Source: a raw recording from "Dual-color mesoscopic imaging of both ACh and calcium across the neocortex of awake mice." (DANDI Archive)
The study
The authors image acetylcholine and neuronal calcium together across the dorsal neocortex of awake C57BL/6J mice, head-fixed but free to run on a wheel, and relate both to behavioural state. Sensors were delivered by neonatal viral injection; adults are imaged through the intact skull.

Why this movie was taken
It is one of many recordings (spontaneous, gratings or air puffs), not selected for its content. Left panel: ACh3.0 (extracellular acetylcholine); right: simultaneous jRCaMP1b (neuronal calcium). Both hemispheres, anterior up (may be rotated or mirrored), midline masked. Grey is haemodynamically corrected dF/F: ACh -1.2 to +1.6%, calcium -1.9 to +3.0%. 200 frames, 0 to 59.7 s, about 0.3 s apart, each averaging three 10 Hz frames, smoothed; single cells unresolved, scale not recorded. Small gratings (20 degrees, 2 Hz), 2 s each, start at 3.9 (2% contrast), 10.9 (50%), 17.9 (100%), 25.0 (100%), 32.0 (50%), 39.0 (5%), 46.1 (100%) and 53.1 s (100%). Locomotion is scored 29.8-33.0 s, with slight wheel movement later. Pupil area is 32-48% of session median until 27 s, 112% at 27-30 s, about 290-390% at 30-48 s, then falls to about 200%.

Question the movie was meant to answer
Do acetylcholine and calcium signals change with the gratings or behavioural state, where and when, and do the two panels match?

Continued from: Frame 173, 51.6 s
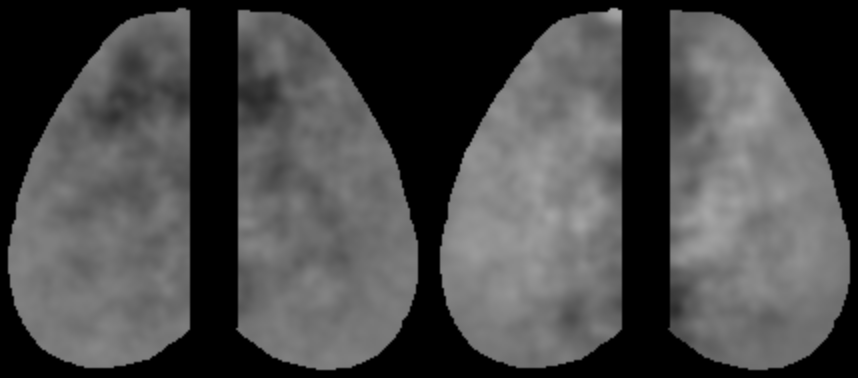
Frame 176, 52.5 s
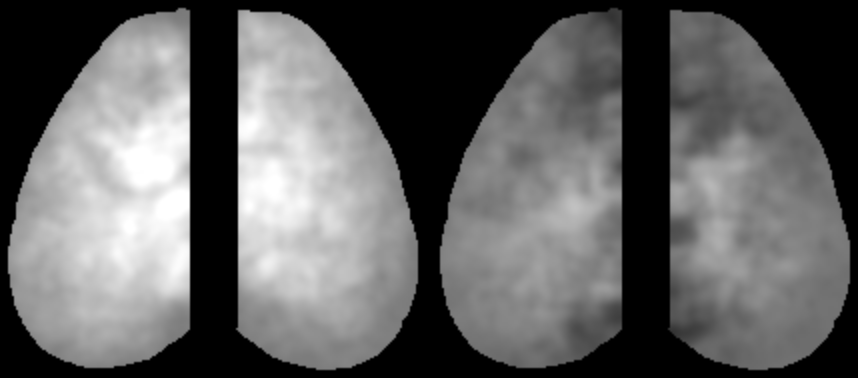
Acetylcholine leaps from near baseline to the display ceiling across both hemispheres within 0.3 s, with no grating on and the pupil shrinking. Until 52.2 s it only creeps upward in central and posterior cortex while frontal patches stay low. At 52.5 s it peaks in medial motor, central and retrosplenial cortex, and far posterior visual cortex rises least. This medial-central pattern resembles the small-pupil surges at 7.5, 12.6 and 19.8 s more than the frontal rises around running. A synchronous basal forebrain volley is possible, but the single step and thin, vessel-like darker lines between the brightest patches favour some vascular or movement contribution.

Neurons do not share the leap. Calcium stays modestly raised in central and medial parietal cortex, where acetylcholine is highest, which argues against immediate local suppression. Medial frontal calcium sinks further, but it was already low before the acetylcholine step, and posterior midline cortex also remains low. The grating at 53.1 s cannot explain either pattern.

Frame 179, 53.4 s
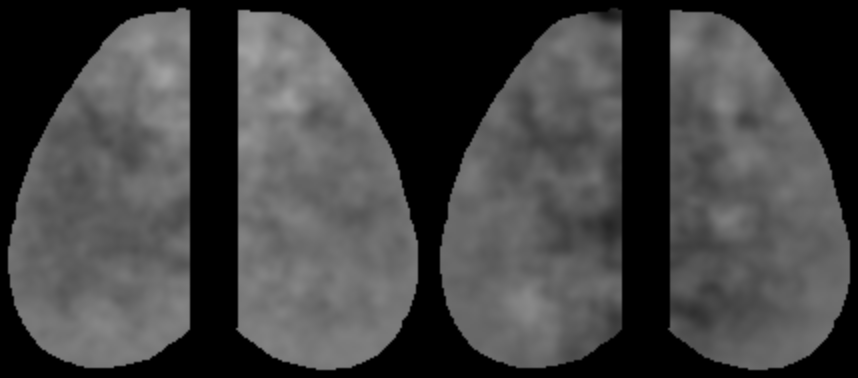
Acetylcholine holds its surge for about 0.3 s, then drains away across both hemispheres. At 52.8 s it remains near the display ceiling and extends further into frontal and motor cortex. By 53.1 s posterior and lateral cortex have fallen most, and by 53.4 s only a slight frontal elevation remains. Brief basal forebrain release, lingering longest frontally as at 50.1 s, is plausible, but so rapid a collapse keeps movement or correction error possible.

Neurons quieten while acetylcholine is still high: by 52.8 s calcium has shrunk to a central strip, and by 53.1 s most cortex is below baseline, lowest along the midline. It partly recovers by 53.4 s as acetylcholine falls. That order allows delayed cholinergic suppression, although the medial frontal and posterior midline lows began earlier.

The 100% grating has just started, and a posterior patch in one hemisphere, probably visual cortex, is slightly raised. This is the hemisphere that stayed active during the 46.1 s grating, and opposite to the spontaneous 24.3 s patch, so an early visual response is possible. However, this hemisphere's posterior cortex was already the more active side at 51.9-52.5 s, before the grating.

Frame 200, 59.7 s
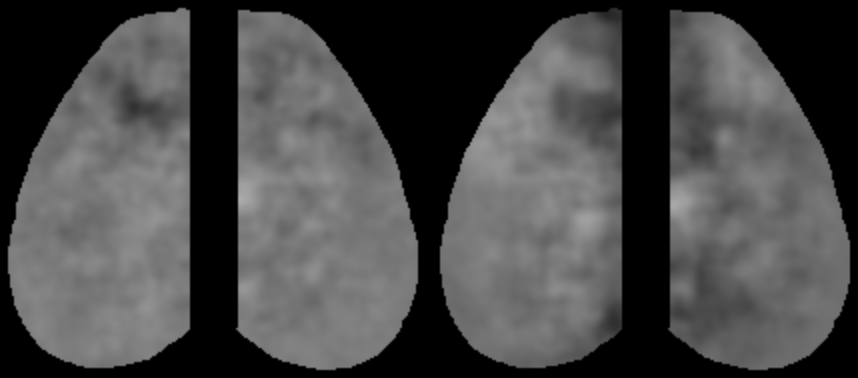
Acetylcholine makes three more swings as the pupil shrinks, without scored running. It is below baseline from 53.7 to 54.9 s, first in central and retrosplenial cortex and by 54.6 s mostly frontally. At 55.5 s it nears the display ceiling across medial central, frontal and motor cortex of both hemispheres, least in far posterior visual cortex, and is gone by 56.4 s. Smaller, more medial-central and retrosplenial rises follow at 57.3 and 59.1 s. Basal forebrain release is plausible, and a frontal surge evidently does not need running, but curved, vessel-like lines within the 55.5 s surge suggest optical contamination.

Neurons do not share the 55.5 s surge, do rise with acetylcholine at 57.3 s, mainly in central and retrosplenial cortex, and lie in a broad trough at 59.1-59.4 s. One cholinergic effect on calcium cannot explain all three. At 59.7 s both signals are near baseline, with a frontal acetylcholine low and only small retrosplenial calcium spots raised.

The posterior calcium patch broadens at 54.6-54.9 s, during the grating, spreads to both hemispheres and fades by 55.5 s, after it ends. It is a possible visual response in the hemisphere favoured at 46-47 s, but weaker than that one and unproven.

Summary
Basal forebrain axons supply most cortical acetylcholine and usually fire more with arousal, whereas gratings drive visual cortex through the thalamus. While the mouse was still and its pupil small, posterior neurons of both hemispheres alternated within fractions of a second between bursts (1.8, 3.0, 24.9 s) and lulls (2.7, 3.9, 26.1 s), resembling quiet-state rhythms, though some steps were too fast for jRCaMP1b alone. Acetylcholine made brief, mostly medial surges (7.5, 12.6, 19.8 s) that coincided with calcium peaks and were followed by calcium lulls, then sank to a deep medial trough (24.3-25.5 s). From 26.7 s, as the pupil widened and about 3 s before scored running, both signals rose and stayed high to about 33 s: calcium across dorsal cortex (peaks 27.3-27.9 and 30.9 s), acetylcholine mainly in frontal and motor cortex, probably through arousal-linked release. Both returned to baseline as running ended. Calcium then swung slowly, with troughs about 5 s apart (39.3, 44.4, 49.5 s), while acetylcholine surged on a different schedule (34.5, 43.8, 49.2, 52.5, 55.5 s). By 59.7 s both were near baseline. Abrupt steps and vessel-like lines suggest that optical contamination contributed to some swings.

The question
This movie answers partly. For behavioural state, yes: from 26.7 to about 33 s both signals were raised together, calcium broadly and acetylcholine most in frontal-motor cortex. It is one arousal episode here, but running bouts in two other recordings of this mouse show the same pairing. Brief acetylcholine surges also occur with a small pupil (7.5, 12.6 s) or without scored running (55.5 s). For gratings, the evidence is weak: the best single candidate is posterior calcium in one hemisphere at 46.2-47.4 s. Averaged over the six gratings of 50-100% contrast, that hemisphere exceeds its partner by about 0.2% more than at other times, rarely matched by shifted timings, but another recording of this mouse does not repeat it. Acetylcholine shows no consistent grating response; the 19.8 s surge may be coincidental. The panels match moderately overall: weakly at small pupil (correlation about 0.4), well around running (about 0.7), and not at all from 34 s (about 0).

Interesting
1. Acetylcholine surges medially in the still mouse at 7.5, 12.6 and 19.8 s, least in far posterior visual cortex. Basal forebrain axons may release in volleys without overt arousal, perhaps with facial twitches, which accompany phasic acetylcholine in other work [PMC13251989] but are not scored here. Confidence is low to moderate, because movement and blood signals are not excluded. Face video, an acetylcholine-insensitive sensor and cholinergic-axon calcium imaging would test this.

2. At small pupil, acetylcholine and calcium peak together, and calcium tends to be low 0.6-0.9 s later. Acetylcholine may help end a burst, or both may follow one network cycle. Causation is uncertain: the later trough near 49 s began before acetylcholine rose, and at 57.3 s both rose together. Lagged correlations over many sessions, muscarinic blockade and silencing of cholinergic axons would test it.

3. Spontaneous posterior bursts are strongest in one hemisphere (3.0, 10.5, 24.3, 24.9 s), whereas calcium during gratings favours the other (clearest at 46-47 s). The second side may be the one driven by the stimulated visual field. Confidence is low, since the area is unmapped, the trials are few and the spontaneous bursts bias the comparison. Retinotopic mapping, repeated gratings and blank trials would test it.

